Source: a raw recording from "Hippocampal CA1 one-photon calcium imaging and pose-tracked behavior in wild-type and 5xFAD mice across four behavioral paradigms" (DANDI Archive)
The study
The authors collected calcium recordings and tracked behaviour from dorsal hippocampal CA1 of wild-type and 5xFAD mice in open fields and a contextual fear task, some with saline or the NMDA-receptor blocker MK-801, for asking how CA1 cells represent place, movement, objects and context.

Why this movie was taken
It is one of 201 sessions, not chosen for its content. Mouse F54 (wild-type male, 12 months) explored the chamber, got a footshock then MK-801 (0.3 mg/kg) a week later, and is here re-exposed 7 days after that, freely moving, with no shock or injection. GCaMP6s (AAV, CAG promoter) brightens as calcium rises. Left: fluorescence, fixed contrast. Right: local dF/F above each pixel's 30th percentile, diffuse background removed, black 0 to white +14.0%; field-wide changes show only on the left. Imaged through a GRIN lens; 2.5 µm pixels; 178 frames, each averaging 10 raw frames (about 0.34 s), so fast events are blurred. The 59.43 s clip starts 175 s into the session. Rigid motion correction (largest shift 3.1 px); bleaching not corrected. No depth resolution. Scored freezing: several bouts between 12.2 and 28.9 s, then 32.4-37.1, 56.1-57.1 and 57.5-58.6 s; a body motion index is given per 2 s.

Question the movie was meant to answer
What calcium activity is seen in CA1 during the memory test, where and when, and does it vary with freezing or movement?

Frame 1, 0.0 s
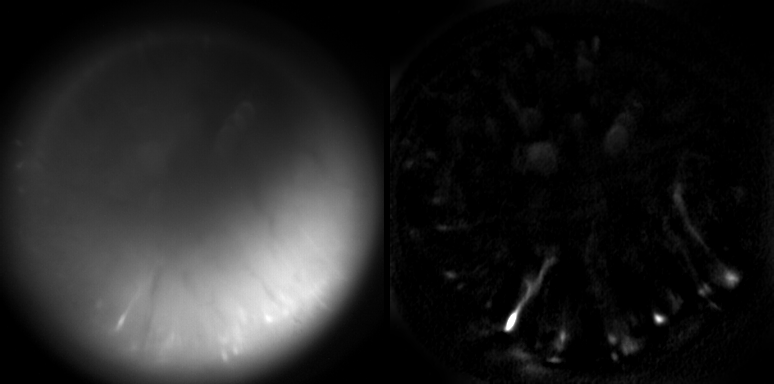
CA1 pyramidal neurons are the main output cells of the dorsal hippocampus. Their somata pack into a thin layer, and each sends an apical dendrite through stratum radiatum to collect CA3 and entorhinal input. Spike bursts open voltage-gated calcium channels, and NMDA receptors and dendritic spikes can add calcium; GCaMP6s reports the sum, decaying over a second or more. In other work, sparse subsets of these cells encode place and context. Here the mouse is back in the shock chamber a week after shock and MK-801, so the drug should have cleared; the test is whether activity varies with freezing or movement.

The network is now sparsely active, and no freezing is scored yet. One neuron is strongly loaded with calcium: its spindle-shaped soma is brightest, and the signal continues up a forking process, probably its apical dendrite. A second compact soma is bright, and several neighbours along the same peripheral arc are weakly active. Their processes point inward, toward the lens axis. The layer may be seen partly side-on, or the dendrites may run down in depth and look radial in perspective; GRIN lenses also have strong astigmatism that distorts structures near the edge (PMC12048154). A fainter long process runs to another soma. Broad, dim patches in the darker region are probably out-of-focus cells. CAG is not neuron-specific, so identity rests on shape. These transients began before the clip, so their onsets are unknown.

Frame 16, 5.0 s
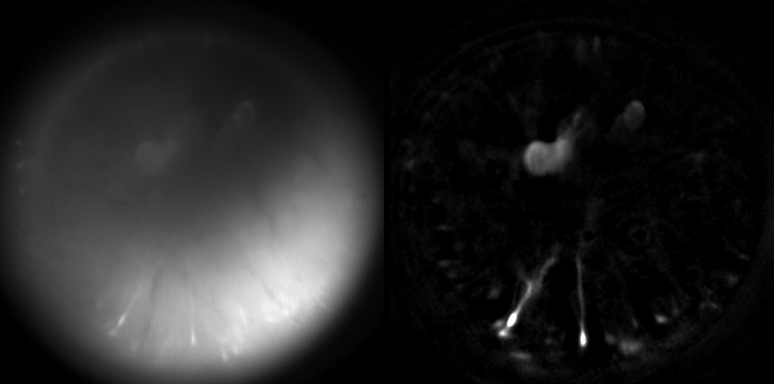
CA1 neurons are taking turns being active, then join in a brief, wide surge at 5.0 s, with no freezing scored. The first neuron's transient runs down: its dendrite falls to half in about 1.0 s and its soma in about 2.0 s. Because each is measured against its own peak, a weaker dendritic signal alone cannot explain the difference. In cortical pyramidal cells too, GCaMP6s signals decay faster in dendrites than in somata (PMC6974354), plausibly because thin processes clear or buffer calcium differently.

By 3.0 to 3.4 s a soma touching it lights up and the process above them brightens again. That process could belong to either cell, but by 5.0 s the first soma is back at its starting brightness, so it has burst again. Between 4.0 and 5.0 s another neuron switches on along its soma and long, straight apical dendrite, probably a burst with back-propagating or dendritic spikes; the averaging hides which compartment led.

The broad central patches brighten briefly at 1.3 to 1.7 s and more strongly at 5.0 s, supporting out-of-focus active cells. Diffuse fluorescence in the central field rises about 7% with the second event, so many blurred cells or processes probably joined. On the side arc, a dendritic signal appears at about 2.7 s and fades.

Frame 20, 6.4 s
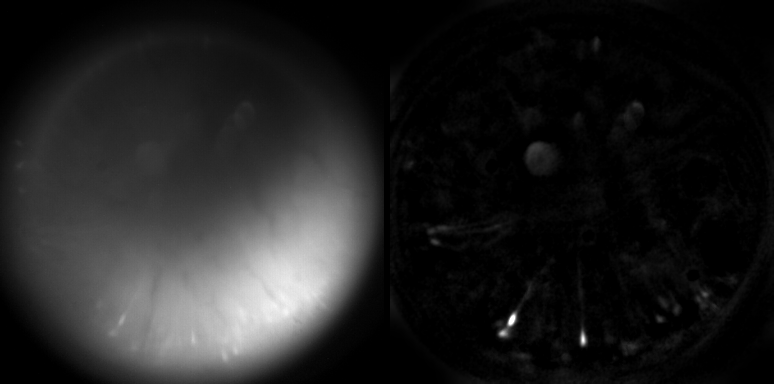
CA1 activity is passing to other cells: the neurons that fired earlier are clearing calcium while new ones switch on, still with no freezing scored. In both the forked neuron and the straight one, the dendrite dims steadily and its far end is nearly lost by 6.4 s, while the somata stay bright. In both cells the dendrite near the soma halves in about 1.1 s, against about 2.3 s in the soma, so faster dendritic decay now appears in a second cell. Neither cell shows a clear renewed burst, and the diffuse surge of 5.0 s has also subsided.

On the side arc, at least two closely spaced processes brighten together between 6.0 and 6.4 s, running inward from small bright spots that are probably somata. They may be neighbouring neurons firing together or branches of one cell. Farther along the opposite arc, a soma and its thin dendrite brighten by 6.0 s, and another soma appears beside it by 6.4 s.

The central patch was probably two out-of-focus sources: its elongated lobe fades by 6.0 s, leaving a round body that declines more slowly. The body is roughly 80 µm across, several times a pyramidal soma, as expected for a cell far from focus.

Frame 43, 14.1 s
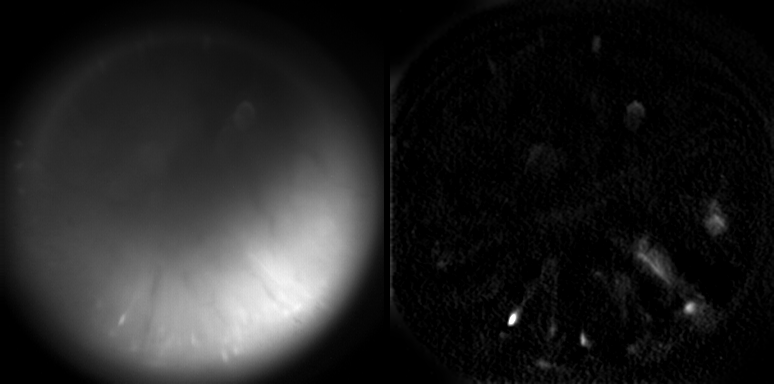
CA1 keeps rotating through small groups of active neurons, and activity continues into the first scored freezing bouts (12.2-13.3 s, then from 13.9 s). After a lull at 7.7 s, a wide surge peaks at 9.4 to 9.7 s: the forked neuron recharges, the straight neuron fires again, and several neighbours fill their somata and long dendrites, probably from shared input. Diffuse fluorescence rises with them. Their dendrites largely clear by 11.4 s, when a soma beside the straight neuron switches on.

A round soma inside the arc lights at 8.7 to 9.1 s, before that surge, and again at 12.4 to 12.8 s with processes on both sides; it could be an interneuron or a displaced pyramidal cell. Its second event falls within the first freezing bout, as does a new burst in the forked neuron, whose dendrite recharges at 12.8 s while the soma touching it stays dim, so that process probably belongs to the forked cell. By 14.1 s both are dimmer, and another soma and broad inward process light just after the second bout begins. Freezing therefore does not shut these cells down, though the diffuse signal dips during the first bout and recovers when it ends.

The central lobe and round body brighten together again at 9.7 s and the lobe fades first, so they may be one blurred cell and its process rather than two sources. The body brightens weakly once more at 13.4 s, as the first bout ends.

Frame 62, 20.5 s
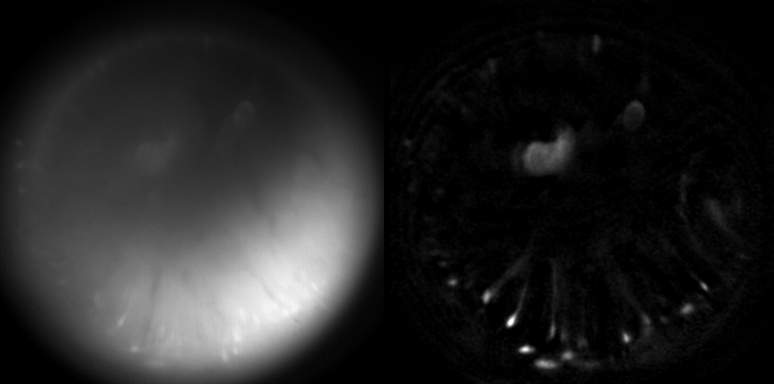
CA1 runs through single-cell bursts during three freezing bouts, then surges in the gap after the last of them. The forked neuron's soma stays loaded while the dendrite above it fills at 15.1 s, is nearly clear at 17.5 s, refills at 18.5 s, fades, then partly refills by 20.5 s. It is probably firing repeated bursts, with the faster-clearing dendrite separating events that merge in the soma. The process at 18.5 s is thinner and steeper than the fork seen earlier, so it may be another branch or an overlapping neighbour's dendrite. The neuron with the broad inward process at 14.1 s loses that dendritic signal by 18.5 s, yet its soma fades over six seconds, suggesting slow clearance plus some continued spiking.

Neighbours take turns: one fills its dendrite at 17.5 s, within a bout (15.7-17.6 s), and another fills a longer one at 18.5 s, within the next (18.4-20.0 s). Freezing therefore does not silence these cells.

By 20.1 to 20.5 s many somata and processes along the arc are active, and the central lobe and round body brighten together, a further joint onset favouring one blurred cell. Diffuse central fluorescence jumps from about 1% below baseline to 8% above it. The surge starts just after freezing stops at 20.0 s, so it may belong to the return of movement or arousal. Weaker central brightening also follows the bouts that ended at 15.1 and 17.6 s.

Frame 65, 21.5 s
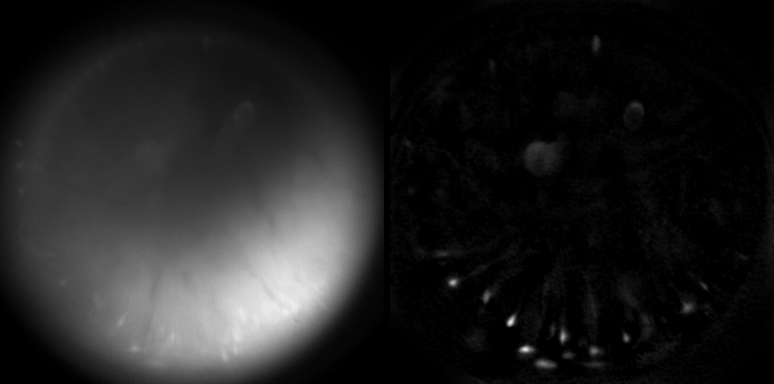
CA1 neurons keep handing activity to close neighbours, here within a few tenths of a second, while the mouse is between freezing bouts (20.0 and 21.6 s). The thin dendrite lit at 20.5 s fades by 20.8 s, just as the soma beside it switches on and a broader process above it fills. A faint process next along the arc appears at 21.2 s, and a soma near its base is brighter by 21.5 s. The staggered onsets suggest separately timed bursts rather than one synchronous volley, but three cells in a row do not show a travelling wave.

Farther along the arc, an already active soma fills a thin dendrite at 20.8 s and largely loses it by 21.5 s, while the soma stays lit. This probably reflects a brief extra burst, with calcium again falling fastest in the dendrite. On the opposite side, a soma and a nearby process brighten from 21.2 s.

The central lobe fades before the round body, as it did before. The diffuse surge that began as freezing stopped is already subsiding before the next bout starts, so it was a brief event rather than a level held throughout the movement.

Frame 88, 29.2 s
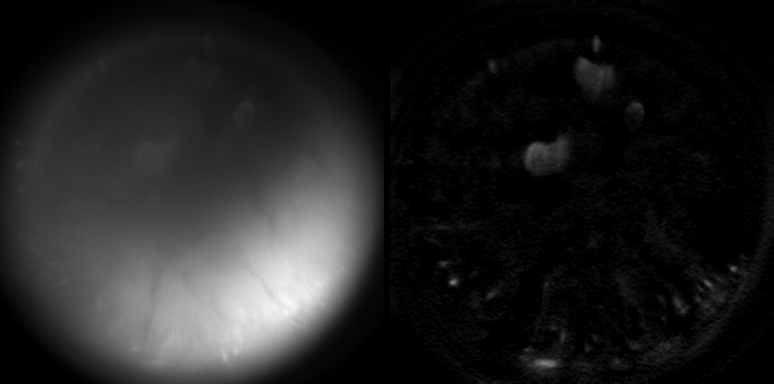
CA1 drops to a smaller active set through three freezing bouts: many arc somata calcium-loaded at 21.5 s clear by 24.2 s, and fewer still stay bright at 29.2 s. The first decline spans the bout at 21.6-24.1 s, but the arc does not recover in the short gaps that follow, so freezing alone does not explain it.

Individual cells still burst. One soma empties by 24.2 s, then is recharged with its dendrite by 25.2 to 25.5 s, within the second bout; the dendrite is largely dim by 26.5 s while the soma stays bright. A side-arc neuron fills its soma and a broad inward process by 27.9 s, within the third bout, and both fade by 29.2 s. The lowermost soma stays loaded throughout, probably through repeated firing or slow clearance.

The central lobe and round body follow the behaviour more closely. They brighten weakly at about 24.5 s and strongly at 26.5 and 29.2 s, each within about half a second of a bout ending (24.1, 26.4 and 28.9 s), and the last two times with a distant patch near the far side. Lobe and patch have faded at 27.9 s while the round body lingers. Input tied to resumed movement or arousal could drive separate out-of-focus cells together. The fast rise and gradual decay look like calcium rather than a passing focus change, though refocusing is not excluded.

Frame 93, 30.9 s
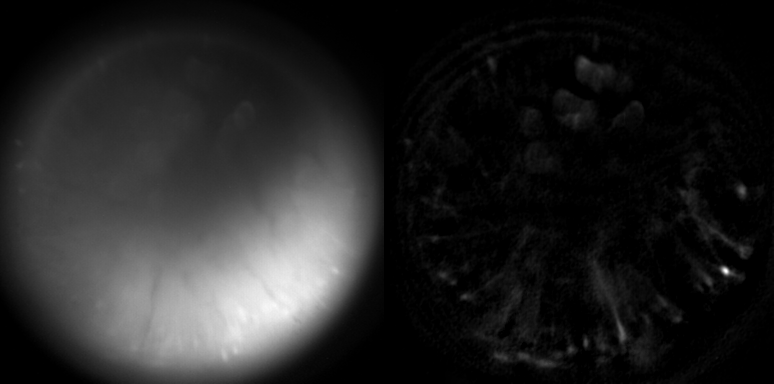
CA1 begins broader recruitment as the mouse leaves one freezing bout (28.9 s) and before the next (32.4 s), and diffuse fluorescence climbs with it. In the central field the diffuse signal rises from about 2% below baseline to 11% above it by 30.9 s, more than residual movement or a loss of sharpness would produce. Probably many out-of-focus cells and dendrites are filling with calcium, though one-photon background can also carry haemodynamic changes.

Two arc neurons fill their somata and thin dendrites at 29.5 s. By 29.9 s others join, including a side-arc neuron whose soma brightens sharply and stays bright after its dendrite dims. At 30.2 s several neighbouring dendrites are loaded together, most fading by 30.9 s as another soma and its broad process switch on. The side-arc soma lights before cells between it and the first pair, which argues against a simple wave along the layer. Shared input, perhaps from CA3, could recruit them. The timing fits resumed movement and repeats the diffuse rises seen as earlier bouts ended, but this one lasts rather than subsiding.

Centrally, the round body fades while new broad patches appear from 30.6 s, probably other out-of-focus cells. The far patch, bright since 29.2 s, outlasts the central lobe, weakening the pairing suggested earlier.

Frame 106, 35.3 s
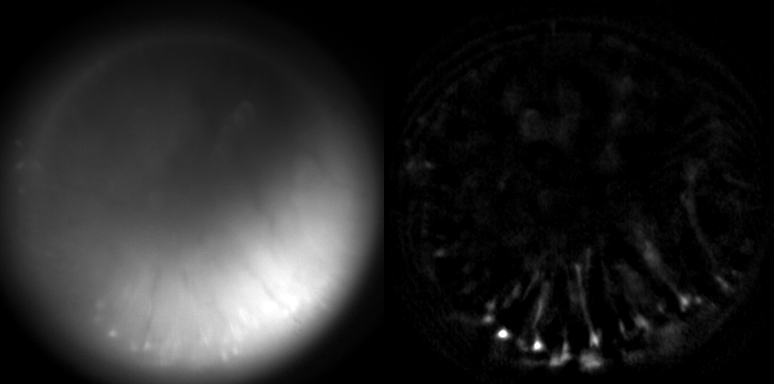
CA1 hands activity from one flank of the arc to the other as the mouse goes from moving to freezing (scored onset 32.4 s), without the population falling silent. At 31.6 s, several side-arc dendrites and two somata with long processes are heavily loaded. The forked side-arc processes are already fading at 32.2 s, so the decline starts before freezing; they are faint by 32.9 s, while some somata clear more slowly.

By 32.6 s, a compact soma on the opposite flank switches on, within a few tenths of a second of freezing onset, and stays bright through 35.3 s with no clear dendrite. It lies within a few micrometres of the soma that touched the forked neuron at 3.4 s, so it is probably the same cell. It probably fires repeatedly, with its dendrite out of focus, though slow clearance could contribute. Smaller neighbours join it, then a lower neuron fills its soma and dendrite at 34.6 s and another by 35.3 s.

Different inputs during freezing could favour these cells, but side-arc processes brighten again at 35.3 s, still within the bout, so the flanks do not divide cleanly by behaviour. Diffuse central fluorescence also keeps climbing, from about 8% to 13% above baseline, while the mouse is still. The dips during earlier, shorter bouts are therefore not a fixed response to immobility. New broad patches light near 34.6 s, about 80 µm from the round body and lobe, which now stay dark; they are probably other out-of-focus cells.

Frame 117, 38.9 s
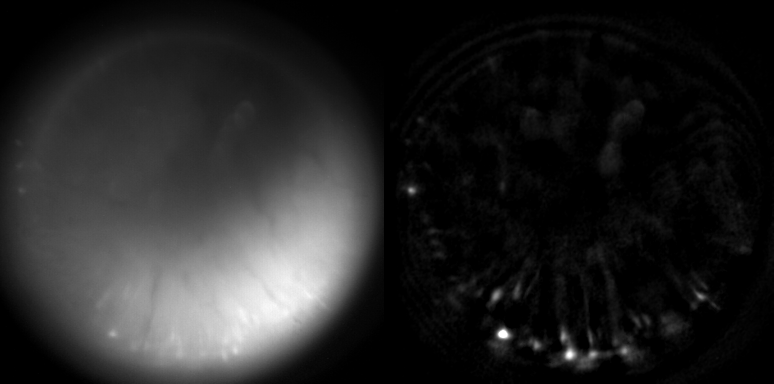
CA1 activity peaks late in the long freezing bout, when the mouse is most still, and continues as the bout ends (37.1 s). The active area along the arc is greatest at 36.3 s. A neuron on the compact soma's flank bursts at least twice around that transition, so its firing is not confined to one behavioural state. Its soma and thick apical dendrite are loaded by 35.9 s, still within the bout. The dendrite is nearly clear at 36.9 s, refills by 37.6 s and fades again by 38.9 s, while the soma stays bright. Refilling marks renewed calcium entry, probably from spike bursts that the slower-clearing soma merges. A thin neighbouring process also lights at 35.9 s but fades more gradually, so it may be a separate cell.

The compact soma rises by about two-thirds between 35.3 and 36.3 s, then drains slowly. This shows renewed firing during freezing, so slow clearance alone cannot have kept it bright. The side-arc processes fade meanwhile. A lower neuron fills its soma and dendrite at 38.3 s; by 38.9 s the dendrite has dimmed and the soma has not.

A broad far-side patch appears at 35.6 s and is nearly gone by 38.9 s, while another nearer the centre lengthens, mostly after the bout ends. The first arose during freezing, so gross movement is a less likely cause there; both are probably out-of-focus cells, though refocusing remains possible.

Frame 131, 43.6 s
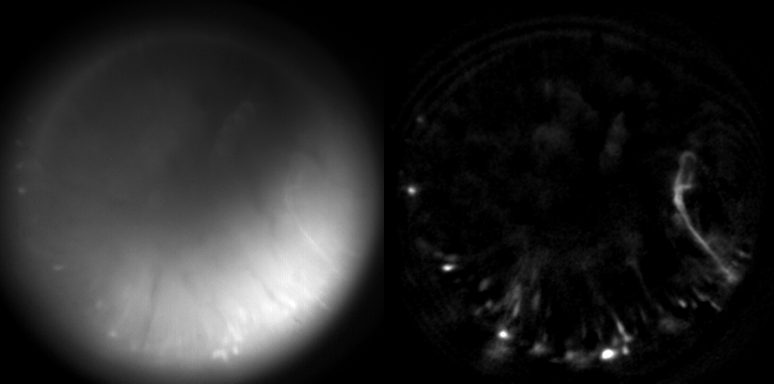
CA1 neurons burst in succession around the arc during a stretch with no scored freezing, ending with one process loading along most of its visible length. A lower neuron fills its soma and long dendrite by 40.6 s. By 41.3 s a side-arc neuron fills its soma and a broad process that bends at its inner end. Its dendrite is nearly clear by 43.0 s while the soma is still visible, again fitting faster dendritic clearance. On the opposite flank, another soma switches on by 42.0 s and peaks at 42.3 to 42.6 s.

Farther along the side arc, several curved processes load weakly at 40.6 s and fade by 42.0 s. Between 43.0 and 43.6 s a long, curved process there becomes intense, with a short apparent side branch and no equally bright soma. It is brightest partway along its length, and the peripheral end, where its soma would lie, brightens less over the same few tenths of a second. A dendritic spike or plateau could produce this, but an out-of-focus soma or overlapping dendrites would look similar. Activity is vigorous without freezing, yet earlier bursts during freezing argue against a simple behavioural switch.

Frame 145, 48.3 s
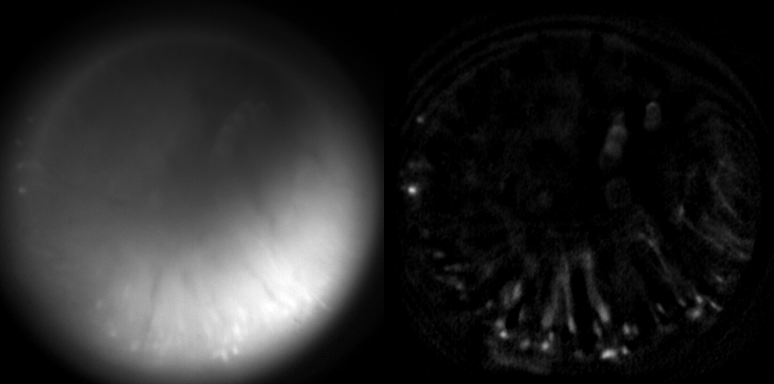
CA1 recruits two small groups of neighbouring neurons about three seconds apart, with a lull between them and no scored freezing. By 45.3 s two adjacent neurons load their somata and thin apical dendrites, which extend inward to a hazy zone that is probably blurred branches. One dendrite is faint by 46.7 s while both somata stay lit, again fitting faster dendritic clearance. At 48.3 s several broad dendrites around them fill together, probably through shared input, though overlap without depth resolution prevents a count of cells.

The intense curved process dims along its length from 44.3 s and is nearly gone by 46.7 s, leaving no bright soma. A dendritic spike or an out-of-focus soma both remain possible. Thinner processes appear nearby at 47.7 s.

On the opposite flank, a broad process stays loaded from 44.3 to 46.7 s, so dendritic signals do not always clear quickly; repeated bursts could sustain it. Two deeper-looking patches brighten gradually and persist, probably prolonged activity in out-of-focus cells.

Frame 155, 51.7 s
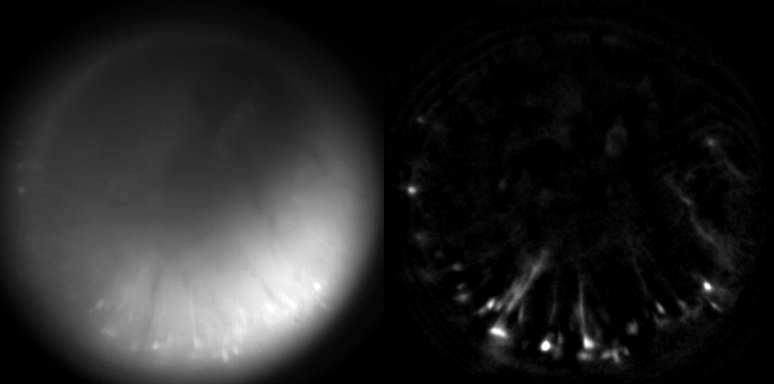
CA1 neurons load in quick succession at scattered sites, with no freezing scored. By 49.0 s a lower neuron fills its soma and thick apical dendrite, probably with a strong burst. The dendrite drains over about two seconds while the soma stays intense, again fitting faster dendritic clearance.

At 50.0 s a side-arc soma becomes very bright together with two diverging inward processes, which both dim by 50.7 s. This shared timing suggests apical branches of one cell invaded by the same burst, although other processes overlap nearby. By 50.7 s a neuron on the opposite flank loads its soma and curved process, and its signal is nearly lost by 51.7 s. Two lower neurons then fill with their dendrites, one broad and one thin. This jumping order suggests separately recruited cells rather than a wave.

At 51.7 s a thin, kinked side-arc process lights along its length, probably a dendrite whose soma is not resolved. The two deeper-looking patches fade gradually, as expected after prolonged activity.

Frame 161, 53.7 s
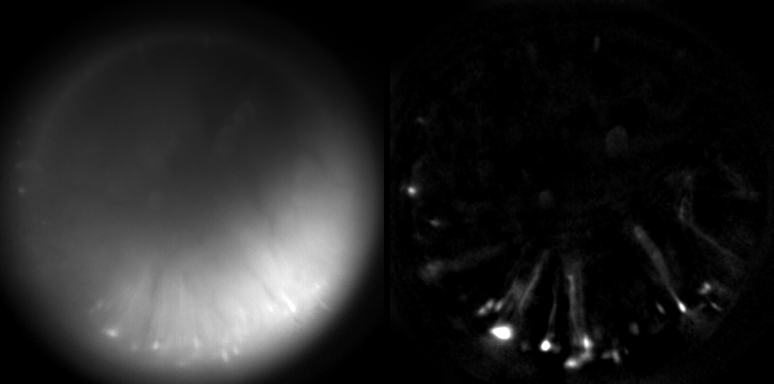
CA1 recruits several more neurons within two seconds, with no freezing scored, while its diffuse signal falls. In the central field the diffuse excess drops from about 12% to 4% above baseline by 53.7 s. The mouse is still moving, so movement alone does not hold that signal up. Sharply resolved cells stay bright, so the blurred population and the in-focus cells are not simply one signal.

On the lower flank, calcium passes between two touching somata. The first, lit by 51.7 s under the broad processes, levels off by 52.0 s as those processes dim. Beside it, about 10 µm away, the compact soma more than doubles between 52.4 and 53.1 s and then dominates the pair. It again shows no clear dendrite of its own, so the broad processes probably belonged to the first cell or to smaller neighbours.

By 52.7 s a second, wider process fills beside the thin dendrite lit earlier, along with an elongated soma at its base, suggesting an adjacent cell. Next to them, the intense soma whose dendrite had drained refills a thin process by 53.1 to 53.4 s, probably a fresh burst. A blurred soma and inward process load on the opposite flank at 53.1 s.

Between 53.1 and 53.4 s a side-arc neuron switches on along soma and dendrite together, too fast here to order the compartments; its dendrite widens inward, probably passing out of focus. The kinked process fades by 52.7 s, then a nearby branched process lights, either another dendrite or a different branch.

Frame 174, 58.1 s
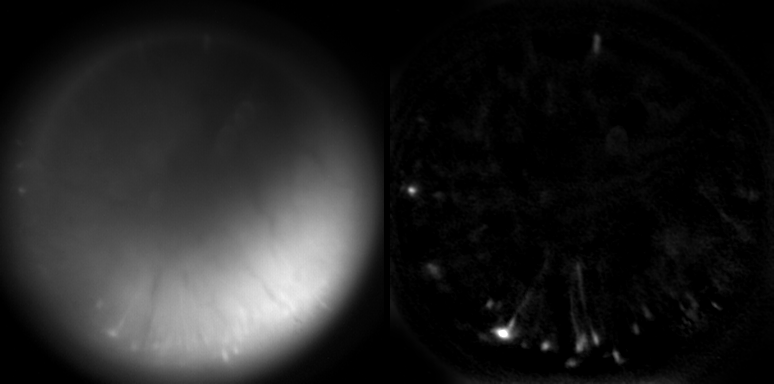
CA1 settles into a smaller active set around two short freezing bouts (56.1-57.1 and 57.5-58.6 s), but the decline starts earlier. The side-arc neuron's dendrite is almost clear by 55.1 s and its soma fades later. The refilled thin dendrite on the lower arc is lost by 54.4 s while its soma drains over about four seconds, as expected if those bursts were not renewed. Diffuse central fluorescence falls to near baseline by 54.4 s, rebounds to about 8% at 55.7 s, then sinks again as the first bout begins.

The wider process beside that dendrite resolves by 55.1 s into two thin, parallel dendrites running down to a crowded group of somata. Two of these somata alternate in brightness through 58.1 s, so they are probably adjacent neurons bursting at different times; which dendrite belongs to which soma is uncertain.

The brightest lower soma stays loaded, then fills a thin dendrite by 58.1 s, within the second bout, probably through a fresh burst. This dendrite is narrower than the earlier broad processes, at least one of which led to a smaller neighbouring soma, so those probably belonged partly to other cells. Freezing therefore accompanies sparser activity here, without silencing CA1.

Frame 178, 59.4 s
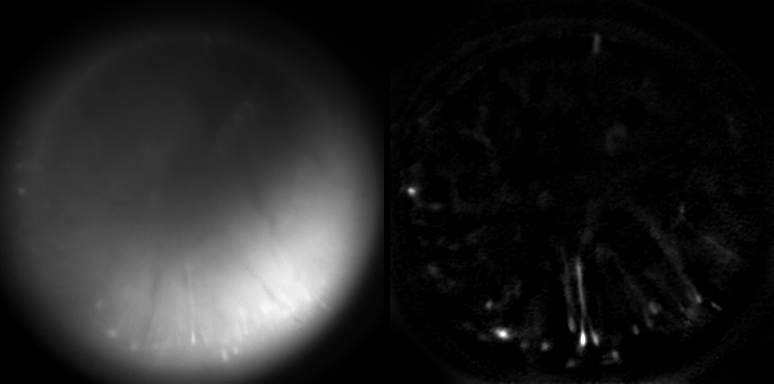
CA1 recruits a few more neurons again as the last scored freezing bout ends (58.6 s), but the first burst starts inside the bout. By 58.4 s a central lower-arc soma brightens sharply with its straight dendrite. Both strengthen through 59.1 s, and a fainter, blurred continuation appears inward, probably its distal dendrite leaving focus. Sustained spiking would explain the continued rise. Meanwhile the brightest lower soma loses its thin dendrite by 58.8 s and dims more slowly.

At 59.1 s an adjacent dendrite fills, with an elongated soma at its base, while side-arc dendrites light together, probably through shared input; residual motion cannot easily produce these cell-shaped signals. The straight dendrite meets two somata at its base, so at least three neurons crowd here. Diffuse central fluorescence also rises by about 4% after the bout, a smaller version of the rises that followed most earlier bouts.

Across the clip, the arc cells change membership in and out of freezing rather than switching off. The diffuse and out-of-focus signal tracked the ends of the short bouts at 12-29 s most consistently, but it climbed through the long bout, so neither follows freezing as an on-off switch.

